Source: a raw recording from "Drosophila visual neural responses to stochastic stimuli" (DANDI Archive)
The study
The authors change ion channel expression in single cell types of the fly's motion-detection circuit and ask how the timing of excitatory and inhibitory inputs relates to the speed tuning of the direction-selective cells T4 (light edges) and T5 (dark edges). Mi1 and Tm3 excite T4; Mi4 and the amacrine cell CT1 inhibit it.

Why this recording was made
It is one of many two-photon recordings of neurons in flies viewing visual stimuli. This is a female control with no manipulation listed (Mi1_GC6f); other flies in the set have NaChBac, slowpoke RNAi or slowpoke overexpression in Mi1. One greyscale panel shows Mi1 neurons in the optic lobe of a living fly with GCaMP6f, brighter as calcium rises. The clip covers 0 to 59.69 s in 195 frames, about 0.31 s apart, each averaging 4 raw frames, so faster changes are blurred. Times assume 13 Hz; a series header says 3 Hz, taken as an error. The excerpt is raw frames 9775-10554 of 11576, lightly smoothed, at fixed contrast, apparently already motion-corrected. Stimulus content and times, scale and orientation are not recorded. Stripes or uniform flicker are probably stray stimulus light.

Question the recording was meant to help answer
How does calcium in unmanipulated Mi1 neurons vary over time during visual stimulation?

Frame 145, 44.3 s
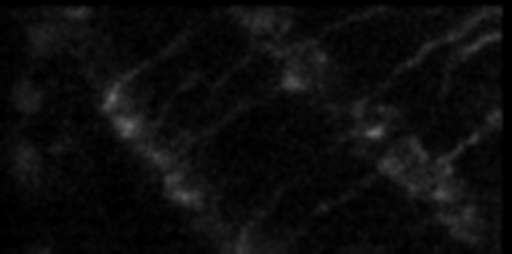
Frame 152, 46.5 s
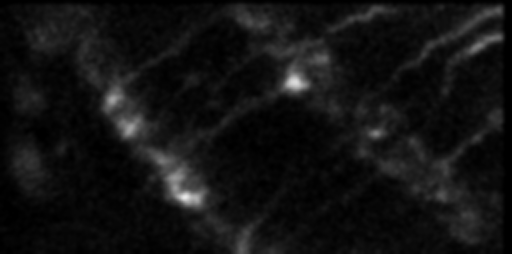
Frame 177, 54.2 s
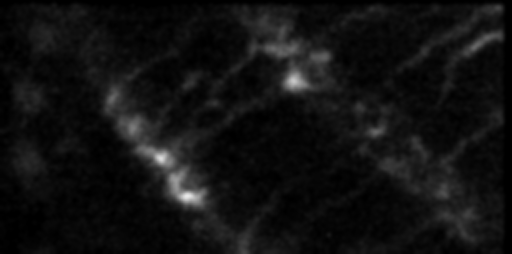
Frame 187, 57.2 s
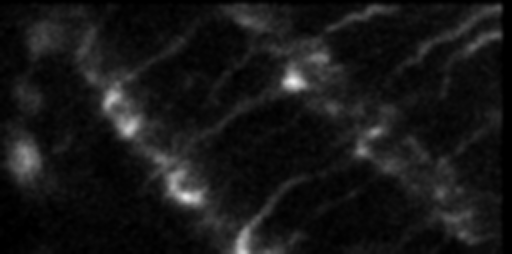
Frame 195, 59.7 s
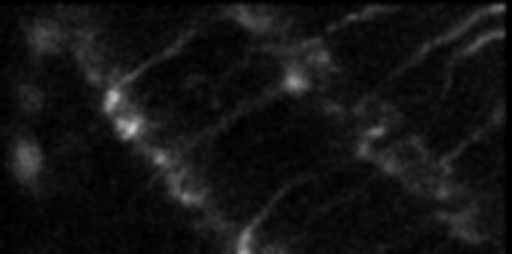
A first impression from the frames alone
Two neighbouring Mi1 cells show a full-size surge in the low phase, including the cell that had almost stopped joining the shared surges. Seen in frames: at 54.2 and 54.5 s these arbors and the crossing neurite are far brighter than at 52.6 s, while the bright pair, thick neurite and somata stay low; at 57.2 s the middle swelling is dim again although the pair, far swelling, thick neurite and farthest soma are high. The middle cell therefore responds outside the shared window and barely within it. This shows that its indicator and focus were still adequate, so its weak responses after 37 s are probably a change in drive or gain. Inference: the stimulus covers both half-cycles with spatial structure, or this small group is excited within the circuit.

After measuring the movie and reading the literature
Two neighbouring fly visual cells brighten out of turn
In one fly, two neighbouring Mi1 cells in the visual system brightened together for about two seconds while most cells in view were quiet, and one of them then barely joined the next shared response; the likeliest but untested reason is that these cells were seeing a different patch of the display.

What could not be tested comes first. The stimulus is not stored, there is no calcium-independent channel, depth was not measured, and the source paper could not be opened. The cause of this event is therefore inferred.

Mi1 cells are columnar: each signals brightening in its own part of the visual field, with arbors in medulla layers M1 and M5. Here most cells rise and fall together about every 10 s. In 1 of 7 low phases, near 54 s, the middle and far M1 swellings and their M5 partners surged together. They averaged 2.3 to 3.0 times baseline over frames 177-181, while the bright pair and somata stayed within about 13% of theirs. At the next shared rise the far cell responded (+1584) and the middle cell hardly did (+345). Correlated fluctuations pair far swelling with M5 spot (0.91) and middle swelling with M5 patch (0.84), so two cells is a fair inference.

Two details were overstated. The surge is near full size only in the far cell (80% of its first rise); the middle cell reached 49%. And a lower-right M5 patch joined about a second later.

An artefact is unlikely. The local pattern matches the earlier peak (0.983), in-plane shifts are small and neighbours keep their brightness. Averaging four raw frames cannot create a rise lasting five or more output frames in selected structures, though it hides the order of onset.

The simplest explanation is local visual drive. Small column groups also act separately in 1 of 2 other controls, cleanly at 29.5 s in rec_15982806, and published work shows localised Mi1 receptive fields. The evidence has limits. The far cell's other out-of-phase peaks are brief, and two of the three (14.8 and 22.5 s) ride on a falling shared surge. The other control is doubtful, and 0 of 3 manipulated flies gave a convincing event, in tests that were weak there.

The reader's claim that indicator and focus were still adequate for the middle cell is supported. The claim of altered drive or gain is only partly supported: its shared rises fell to 0.12 of the first, the lowest but for the hook neurite (0.09) that goes with it, but all 12 measured regions also declined and soma 1 fell to 0.28. What that column saw cannot be told from adaptation, and circuit-generated activity is not excluded.

This is a real, single event in one fly, of an ordinary kind. It would become interesting only if the stimulus log showed no change at that place and time.

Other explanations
1. Spontaneous or circuit-generated activation of a small column group (14%). For: single event for the middle cell, stimulus unknown. Against: recorded during a visual session, similar local activity in another control. No dark or blank-screen test exists in these data.
2. Cell-specific loss of gain to the shared stimulus plus a separate local stimulus (12%). For: the middle cell falls furthest (0.12 of its first rise at 57 s, vs 0.67-0.69 in the pair, 0.70 far, 0.81 soma 3). Against: all 12 regions measured were below their first rise at 47 s and 57 s, and soma 1 also fell to 0.28, so the fall is partly general.
3. Depth movement or motion-correction artefact (3%). For: z was not measured and there is no second channel. Against: event-region pattern 0.983 with the earlier peak, shifts about 1.3 px or less around the event, neighbours unchanged.
4. Bleed from far to middle swelling (1%). Against: at 57 s far is +1584 with middle only +345.

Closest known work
Nearest: PMC13211874 (passages opened). Same: GCaMP6f in Mi1, two-photon, ON responses to flashes (transient then plateau), localised STRFs from 5-degree ternary bars, from which different columns can respond at different times. Differs: averaged, stimulus-aligned data; no single out-of-phase event in the passages read. Left as new: only this one unaligned event.
PMC6823504 (passages opened): Mi1 voltage and glutamate at about 13 Hz under full-field binary flicker; differs in indicator, and a purely full-field stimulus would not by itself predict a local event.
PMC6079023 (passages opened): Mi1 depolarises to light increments; no spatial asynchrony in the passages read.
PMC8371135 and PMC5435463: search results only, not opened.

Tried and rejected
Rejected: saturation (at most 0.26% of pixels), in-plane motion or refocus, bleed from the far swelling.
Averaging, projection and excerpting: no projection was made as far as the record states, and the clip is one continuous excerpt. Averaging 4 raw frames with 1 px smoothing can blur onset and flatten peaks, but cannot make a rise lasting 5-9 output frames in separated structures only. It can hide ordering below 0.31 s, so who led is untested. Excerpting limits the count: 780 of 11576 raw frames, so 1 of 7 low phases may not represent the recording. Fixed contrast with gamma was inverted before measuring.
Measurements against the reading: middle cell 1 of 7 low phases; 14.8 and 22.5 s far-cell peaks sit on a falling shared surge; general decline in all 12 regions; background, M5r1 and thick neurite also rise a little; the cluster detector does not isolate the two named cells; most other movies give no clear event.
Literature searches found no report of such single-group events in Mi1.

